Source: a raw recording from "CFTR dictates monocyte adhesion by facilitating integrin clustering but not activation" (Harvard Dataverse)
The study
The authors ask how CFTR, the channel mutated in cystic fibrosis, bears on monocyte adhesion and on integrins, the adhesion receptors. In this assay monocytes are perfused through a flow chamber, described in the paper as coated with P-selectin and ICAM-1. The cell source is not recorded here; other folders use human blood monocytes.

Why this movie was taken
It is one of many recordings over three days, with or without the chemokine CCL2 and with 0, 10 or 50 µM inhibitor, made to compare conditions. 'Adherence' names the assay, not each cell's behaviour. Greyscale is transmitted light with DIC-like relief; nothing is labelled, so integrins cannot be seen. Dark bands at top and bottom appear to be channel walls. Flow runs right to left (inferred). One field, 30 raw frames 0.1 s apart (inferred), 0 to 2.9 s, about 0.97 µm per pixel (inferred), without registration or shading correction. Inhibitor compound and timing, shear stress and time since flow began are unknown. Cell density differs between fields, and 3 s cannot show slow changes.

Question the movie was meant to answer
How do monocytes treated with CFTR inhibitor, without CCL2, behave on the coated surface under flow?

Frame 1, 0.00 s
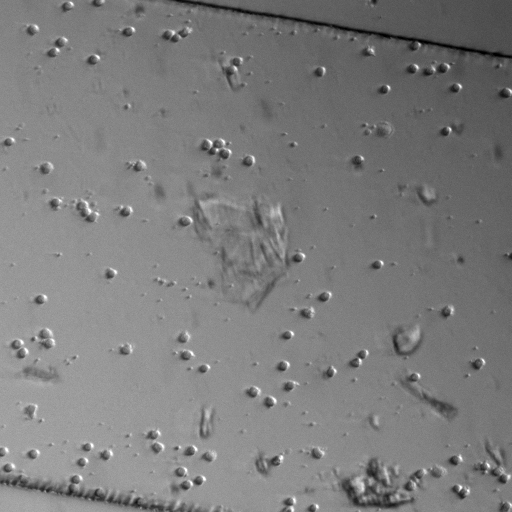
Monocytes have settled or been captured on a surface that mimics inflamed vessel wall. In such assays, PSGL-1 on the monocyte makes brief bonds with P-selectin; bonds forming at the front and breaking at the rear let the cell roll under flow. Firm arrest normally needs β2 integrins such as LFA-1 to switch to a high-affinity state and hold ICAM-1, a switch that CCL2 drives through its receptor CCR2. CCL2 is absent here and CFTR, an anion channel, is inhibited, so the experiment asks whether losing channel activity alone changes how cells roll, stop or detach.

Dozens of monocytes are scattered between the channel walls, singly and in groups of two to four. Most are compact and round, with sharp relief that puts them near the focal plane of the surface. They show no obvious spreading, which fits either selectin-tethered rolling or recent, rounded arrest. A few are irregular, and one broad, granular cell may be flattened or damaged. Much smaller bodies lie between cells and against some of them, possibly platelets or cell fragments. One frame cannot separate rolling from arrested cells, or reveal integrin state; displacement over the next frames must do that.

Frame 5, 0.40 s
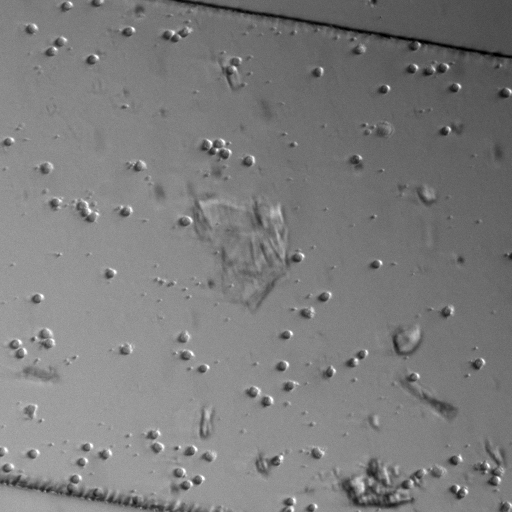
The monocytes now split into at least two mechanical states. Many hold still, including the tight group of four beside the large central structure, while others creep downstream by up to about a third of their diameter in 0.4 s. The debris and almost all small bodies stay put, so this is cell motion rather than field drift; freely carried cells should move much faster. It is probably slow rolling on P-selectin bonds to PSGL-1 that re-form as fast as they break. Integrins may already help: in neutrophils, P-selectin can activate β2 integrins near PSGL-1 in under a second, and ICAM-1 binding then slows rolling (PMC9692129).

Two cells slip further. Near the upper wall one advances almost a full diameter, mostly in the second half of the interval, and rounds up from an angular shape, suggesting that a tether gave way. Near the lower wall another, touching a held granular cell, travels about four fifths of a diameter from 0.1 to 0.4 s, passes round that cell and stays against it. Elsewhere, in one touching pair the downstream cell edges away while its partner barely moves, so bond strength appears to differ even between neighbours.

Holding still for 0.4 s does not prove integrin arrest without CCL2: a long selectin pause would look identical. One condition also cannot show what the inhibitor contributes.

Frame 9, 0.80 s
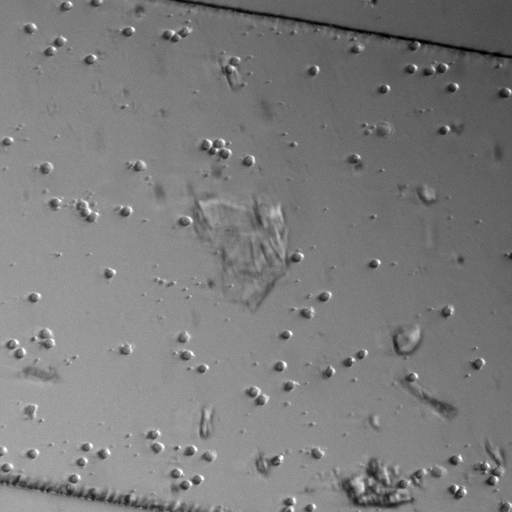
The rolling monocytes keep moving at uneven speeds, and one shows what a single slip may look like. In the pair below the large central structure, the downstream cell stays put while the other slips about half a diameter in the first 0.2 s, from 0.4 to 0.6 s, then halts against its neighbour for the rest of the interval. Its smooth rear edge is drawn out to a point after the slip and stays so. Probably some rear selectin tethers failed and flow carried the cell until remaining or new bonds, or contact with the stationary cell, caught it; the pointed rear suggests that something there still pulls on its membrane. The neighbour is not displaced, so it is held more strongly.

Other cells, such as a lone one below the upper wall, creep more evenly, by up to about a third of a diameter, as expected when many short-lived bonds share the load. The pair seen parting earlier keeps separating.

The group of four and many granular or irregular cells have now held for 0.8 s. Perhaps they have a larger contact area or more bonds, but integrin arrest remains unproven.

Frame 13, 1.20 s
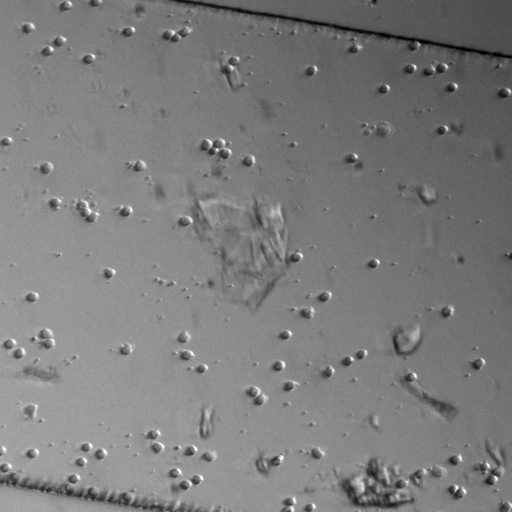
Slow rolling continues in the mobile monocytes, now mostly as a creep rather than jumps. Lone round cells advance by up to about a quarter of a diameter, and one near the lower wall shifts a little in nearly every 0.1 s step. This suggests several short-lived bonds, probably P-selectin with PSGL-1, sharing the load so that no single rupture releases the cell.

The cell that earlier jumped against its neighbour edges slightly further downstream and changes relief, as if turning, while the neighbour still holds. Its halt was therefore a pause, not a lasting arrest.

The group of four and many cells with an irregular outline or attached small bodies have not moved for 1.2 s. If those bodies are platelets, they might add bonding sites, but damaged, passively stuck cells would look the same. Some smooth cells hold too. No clear spreading or detachment appears, so integrin arrest remains unproven.

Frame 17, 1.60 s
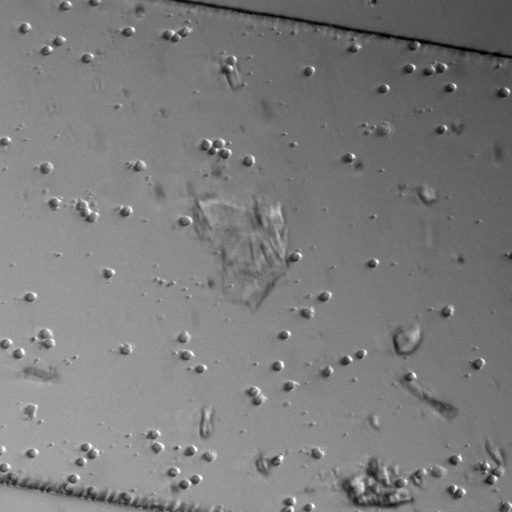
The monocytes still roll unevenly, and one near the lower wall now speeds up. Over four successive 0.1 s steps of roughly even length it moves about two thirds of a diameter downstream, around twice its distance in the previous 0.4 s, until it comes up against a neighbour that scarcely shifts. Its relief changes on the way, consistent with turning. Unlike the earlier abrupt slip, this looks like a run of steps in which probably fewer P-selectin bonds share the load, so each rupture lets the cell travel further. Whether the neighbour will halt it is not yet clear.

Other lone round monocytes creep by up to about a third of a diameter, while the group of four and many irregular cells still hold, so the two mechanical states persist. The one small body below the upper wall that has been moving now travels about half a monocyte diameter, so at least some of these bodies are not fixed; it may be a weakly attached platelet or fragment.

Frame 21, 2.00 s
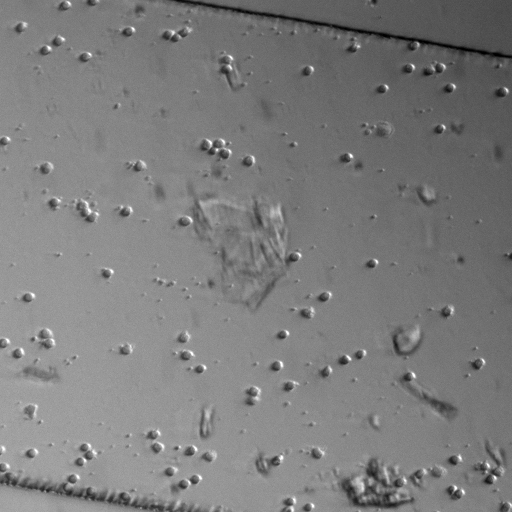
Contact with a held neighbour slows a rolling monocyte but does not arrest it. In the pair below the large central structure, the cell that slipped earlier and has since only crept hardly moves until 1.8 s, creeps slightly, and slips about half a diameter downstream in the last 0.1 s step. It passes along its neighbour with its body ahead and its drawn-out rear still trailing between the two cells. A likely cause is rupture of remaining rear P-selectin bonds, after more than a second of strain on that rear edge, although slow pivoting against the neighbour, or an attachment to the neighbour itself, could also have loosened it. The neighbour stays put.

Just below the upper wall, the upper cell of another pair advances about a third of a diameter over several steps while its partner barely moves. Lone round monocytes mostly creep a tenth to a third of a diameter, and one near the upper wall, which had been slower earlier, moves slightly more than a third. The group of four and most granular cells have now held for 2 s, still too short to separate integrin arrest from long selectin pauses or passive sticking.

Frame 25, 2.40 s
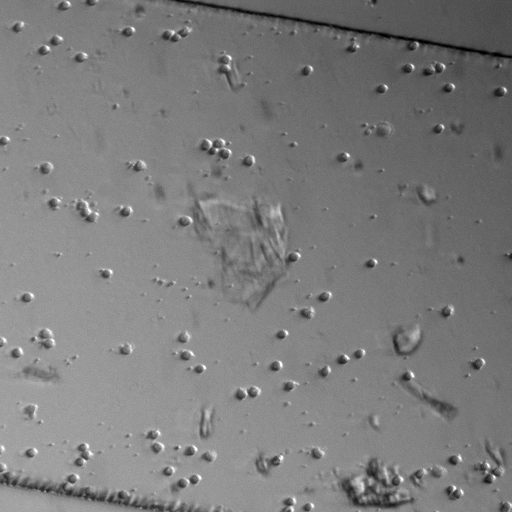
A rolling monocyte now appears to be held by its neighbour as well as by the surface. In the pair below the large central structure, the mobile cell swings around its stationary partner from alongside to directly downstream. It travels about one diameter, mostly in the first 0.1 s step, and in that step its drawn-out rear projection disappears, as if a tether had broken or recoiled. From 2.2 s it stays against the partner. Its path curves across the stream toward the partner's lee, as if a cell-cell link acted as a pivot. In other leukocytes, L-selectin binding PSGL-1 can form such links; a bridging platelet or a stretched surface tether could also do it, and disturbed flow in the partner's wake may contribute. Contact did not stop the cell, but it may have kept it from being carried away.

Other mobile monocytes creep up to about a third of a diameter, while a lone one below the upper wall speeds up and covers nearly half a diameter over several steps. The group of four still holds, so the contrast between rolling and held cells persists.

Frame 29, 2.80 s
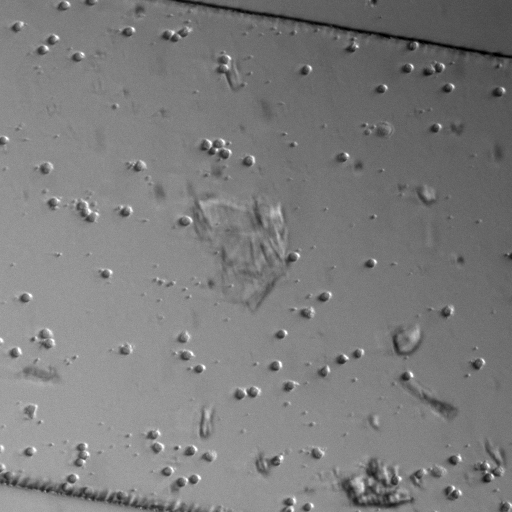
Slow rolling continues, and the contrast between mobile and held monocytes lasts almost to the end of the recording. Lone round cells mostly creep by up to about a third of a diameter. One near the upstream-facing side of a neighbour below the upper wall is among the fastest, and a cell above the lower-wall group moves a little in almost every 0.1 s step, as expected if overlapping P-selectin bonds share the load.

In a cluster of three near the lower wall, the middle cell slides about a quarter of a diameter between its neighbours; the lower one hardly moves and the upper one shifts slightly. Contact again permits motion, though it may add drag. The cell that swung around its partner below the central structure stays close downstream, creeping only slightly, so any link is either still holding or has been replaced by new surface bonds.

The group of four still holds after 2.8 s, without visible spreading. Integrin arrest, long selectin pauses and passive sticking remain possible, and the inhibitor's contribution needs the untreated comparison.

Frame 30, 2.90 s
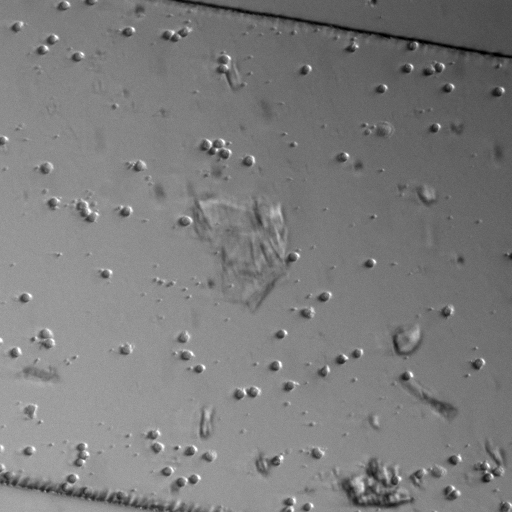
Little changes in this last 0.1 s, and the monocytes end the recording in the same two states. A few lone round cells creep downstream by about a tenth of a diameter or less, including one near the lower wall and one below the upper wall. In a touching pair near the lower wall, the upstream cell blurs at its rear, as if it were starting to turn or shift against its partner. Such short steps fit overlapping P-selectin bonds with PSGL-1 that break and re-form; no large slip or detachment appears. The group of four and most granular cells still hold, without spreading.

Over the whole 2.9 s, this inhibitor-treated population without CCL2 therefore includes slow rollers, cells that alternate slow creep with slips, and cells that hold throughout. Holding could reflect LFA-1 bound to ICAM-1, long selectin pauses or passive sticking, which longer recording or integrin blockade could help separate. Whether CFTR inhibition shifts the balance between rolling and holding cannot be judged without matched untreated fields.

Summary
In this assay, monocytes roll when PSGL-1 bonds to P-selectin break at the rear and form at the front; firm arrest normally needs activated β2 integrins holding ICAM-1. From 0 to 2.9 s the monocytes behaved in two main ways. Roughly half rolled slowly downstream, typically from about a third of a diameter to somewhat over one diameter in total (median near 2 µm/s), and two went two to three diameters. Many others, including the group of four, held throughout. Some rollers moved unevenly. By 0.4 s a cell near the upper wall jumped almost a diameter, then only crept, and one near the lower wall slipped nearly as far round a held granular cell. A cell below the large central structure slipped by 0.6 s, crept for more than a second with its rear drawn out to a point, slipped again at 2.0 s, then swung around its held neighbour by 2.4 s. Near the lower wall, one cell sped up from 1.2 to 1.6 s and later slid between two neighbours. These slips probably reflect tether rupture and re-formation. I saw no clear spreading or release into free flow, and few cells switched state.

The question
The movie answers partly. Inhibitor-treated monocytes without CCL2 stayed attached to the surface: many rolled slowly, often creeping and sometimes slipping, while many others held. Comparing 0.00 with 2.90 s separates these groups best; 0.60, 2.00 and 2.10 s show slips. The rollers show that many cells were not firmly arrested, as might be expected without chemokine. Slow rolling need not be selectin alone: in neutrophils, P-selectin can activate β2 integrins locally within a second (PMC9692129). The held cells are ambiguous: integrin arrest, long selectin pauses and passive sticking all fit, and 2.9 s is too short to separate them. Two untreated fields without CCL2 from the same day also mix rollers of similar speed with held cells, so the mixture is not peculiar to the inhibitor. A field with CCL2 and 10 µM inhibitor holds nearly all its cells. Single fields of differing density cannot show whether CFTR inhibition shifts the balance; that needs counts over many matched fields at 0, 10 and 50 µM, with and without CCL2.

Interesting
First, the cell that swung around its held neighbour (2.0 to 2.4 s) and stayed beside it suggests a cell-cell link, perhaps L-selectin with PSGL-1 or a bridging platelet. A lower-wall cell that slipped round a granular cell by 0.4 s also stayed against it. Confidence is low to moderate: there are only two such events, and wake flow or a surface tether could explain them. Blocking L-selectin, labelling platelets and imaging faster would test it.

Second, many monocytes with attached small bodies held throughout. If these are platelets, they might add bonds or activate integrins; damaged cells could equally stick and shed fragments. Confidence is low, because some smooth cells held too. Label CD41 and a viability dye, then compare platelet-depleted samples.

Third, one small body below the upper wall moved about one monocyte diameter over 2.9 s while most others stayed fixed. It may be a platelet or monocyte vesicle carrying PSGL-1 and rolling on P-selectin. The motion is clear, its identity is not. Blocking P-selectin and labelling CD41 and CD14 would test this.

